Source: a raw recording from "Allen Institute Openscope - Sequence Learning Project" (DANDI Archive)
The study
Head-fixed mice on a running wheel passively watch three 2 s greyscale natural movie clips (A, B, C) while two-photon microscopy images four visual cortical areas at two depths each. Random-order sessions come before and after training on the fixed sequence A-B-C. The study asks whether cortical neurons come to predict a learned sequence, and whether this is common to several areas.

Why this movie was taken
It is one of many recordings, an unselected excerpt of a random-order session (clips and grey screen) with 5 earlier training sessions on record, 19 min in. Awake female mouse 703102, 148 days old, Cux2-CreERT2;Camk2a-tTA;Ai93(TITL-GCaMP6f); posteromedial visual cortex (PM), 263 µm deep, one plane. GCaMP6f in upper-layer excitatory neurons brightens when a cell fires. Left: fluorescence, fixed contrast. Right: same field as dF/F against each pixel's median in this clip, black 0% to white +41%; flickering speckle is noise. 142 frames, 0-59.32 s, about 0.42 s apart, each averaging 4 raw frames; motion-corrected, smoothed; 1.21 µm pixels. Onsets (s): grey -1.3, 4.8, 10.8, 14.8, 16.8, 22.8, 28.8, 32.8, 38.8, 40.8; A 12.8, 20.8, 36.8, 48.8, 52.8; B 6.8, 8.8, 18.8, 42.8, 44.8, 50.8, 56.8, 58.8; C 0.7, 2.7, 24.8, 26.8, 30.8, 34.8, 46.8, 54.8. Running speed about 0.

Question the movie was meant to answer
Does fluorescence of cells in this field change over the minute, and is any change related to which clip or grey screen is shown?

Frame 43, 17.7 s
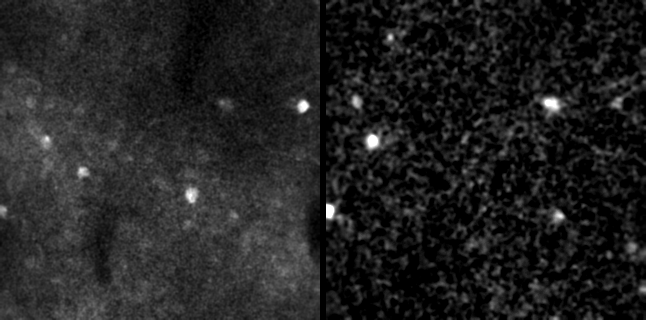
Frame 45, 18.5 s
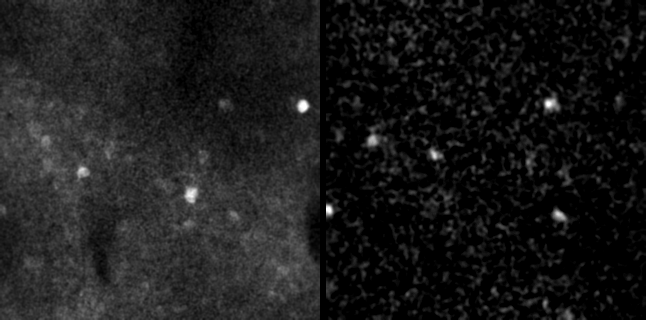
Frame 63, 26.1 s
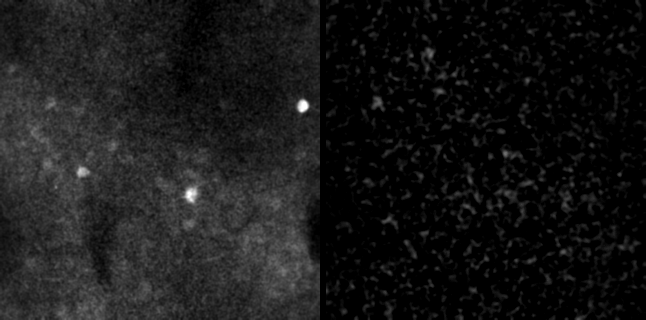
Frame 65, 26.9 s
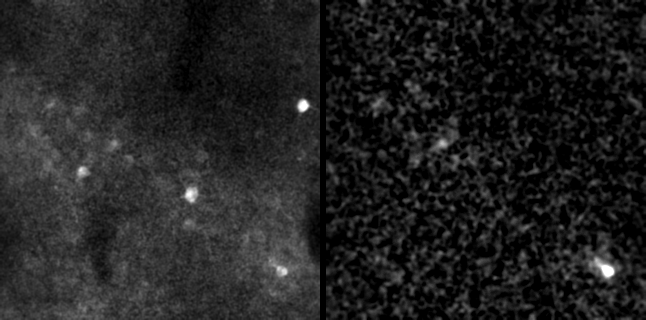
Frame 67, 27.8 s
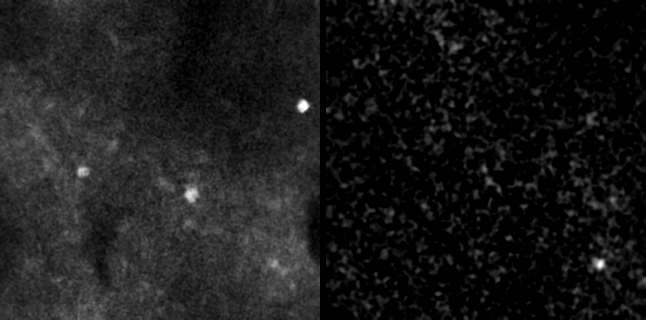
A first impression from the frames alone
One neuron fires in the last 0.2 s of every clip A, whatever comes next. Seen: this cell rises about 1.9 s into all five As (14.7, 22.7, 38.7, 50.5, 54.7 s; strong at 38.7 s, faint at 50.5 s). The next stimulus was grey three times, B once and C once. It rises more weakly late in several Cs, and not late in B or grey. The rise precedes the clip's end, so it is not an offset response. Earlier notes report late-A firing at the matching position in all ten As of a training recording six days earlier. Known: brief movie-fields are common in mouse higher visual areas. Inference: image content at the end of A most likely drives it. After A-B-C training, a learned signal that B is due would have the same timing, and this movie cannot separate the two.

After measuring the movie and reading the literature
One neuron fires as clip A ends
In a one-minute excerpt, one visual-cortex cell in an awake mouse brightened briefly around the end of all five showings of one film clip, whatever came next, most simply because it responds to the pictures there, although that cause was not tested.

The tests that would settle the cause cannot be run here: this cell before training, the frames of clip A, or A cut short. What follows is one cell, seen in one minute, with two other minutes from the same mouse.

Seen: a small soma in area PM brightens for about one 0.42 s frame around the end of clip A in 5 of 5 showings, four clearly (dF/F 0.19-0.46) and one weakly. In the same window B does so in 0 of 7, grey in 0 of 9 and C in 1 of 8. The weakest A response exceeds every circular shift of this cell and of 90 ROIs at any lag, although a median-based version was only p=0.05. It is soma-sized and unrelated to the bright neighbour, image shift or field brightness. Frame averaging blurs it but could not create locking to A.

Six days earlier, in training, 6 of 10 As pass the same threshold, B 0 of 10 and C 0 of 9; next day 2 of 6 As, C 1 of 4, others none. That is 13 of 21 As overall: a preferred phase, not a response to every A.

Timing is coarser than first claimed. Fitted onset is 1.62-2.02 s, depending on whether labels mark the start or centre of each average, so the rise probably, not certainly, precedes the clip's end. Clip C also raises the cell, by about 5% in 8 of 8, in early and late halves, with late peaks in 4 of 8 in a wider window. This was found after the fact and is absent in the other two movies.

Inferred, untested: image content late in A drives the cell. Random order, a smallest response before B (one case) and a similar second cell fit this. Against it, bumps follow A by 0.5-1.0 s in 2 of 5, and in training the response spans the A-to-B change. A response to the end of A is therefore a real rival. A learned signal that B is due is not excluded, since a cue-driven prediction would persist in random order, but nothing favours it; ramps before onset are known at baseline without training.

The nearest paper opened reports fixed-segment movie-fields in 97% of recorded visual neurons including AM-PM; V1 episodes keep timing for weeks while gain varies. Only one more example is left as new. No source paper was found.

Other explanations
1. Response to A's disappearance or the change of picture specifically after A, about 18%. For: fitted onset reaches 2.02 s under one label convention; the training response spans the A-to-B change. Against: A 48.8 is already z 2.4 in the frame labelled 1.69 s; ends of B and grey evoke nothing.
2. Learned signal that B is due, about 6%. For: five earlier training sessions; cued prediction would survive random order; the training response is present. Against: no larger response before B (only one such A, so hardly a test) and the C response is unexplained. The decisive pre-training test cannot be run.
3. Noise, motion or bleed-through, under 2% in the main movie. In training a nearby soma (x 48, y 190) correlates at r=0.27 and is itself raised late in A (z 1.5), so slight contamination there is possible, although the event map peaks on the cell.
4. Arousal, pupil or eye movement at the end of A, about 2%. Running is zero and most cells do not join; eye data not available.

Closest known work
Nearest, PMC10619982 (passages opened): movie-fields in 97% of LGN, V1 and AM-PM neurons of passive mice, 0.02-20 s long. Same: firing at a fixed movie segment, area group including PM. Differs: one repeated movie, no sequence training. What is left as new is only one more example, at the end of a clip from a trained sequence, shown in random order.
PMC8397750 (passages opened): V1 episodes of median 0.66 s, stable timing and unstable gain over weeks. Same: brief, variable size across days. Differs: V1, GCaMP6s, no sequence.
PMC10849505 (passages opened): V1 sequence learning; activity when an expected element is omitted; ramping before onset already at baseline. Differs: held images, V1.
PMC13496207 (abstract opening only): passive-viewing ramps attributed to intrinsic timing. Not opened.
PMC8397766 (abstract opening only): V1 movie responses drift across sessions. Not opened.

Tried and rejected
- Bleed-through from the bright soma, motion, whole-field brightness: rejected.
- Look-elsewhere chance: median version borderline (p=0.05), minimum-of-five version clear.
- Training circular-shift null: a few shifts equal or beat the observed value; all fall 0.11-0.57 s later in the same cycle phase, so they reflect the broad response, not chance.
- Amplitude by next stimulus: five As, one before B; no power.
- C response in other movies: absent in training (one of nine Cs raised) and next day; found after the fact.
- Next day: dimmer, about 14 µm shallower by label, local image correlation 0.72; its weakness may be a plane difference.
- First training script crashed after A and B; rerun in a check.

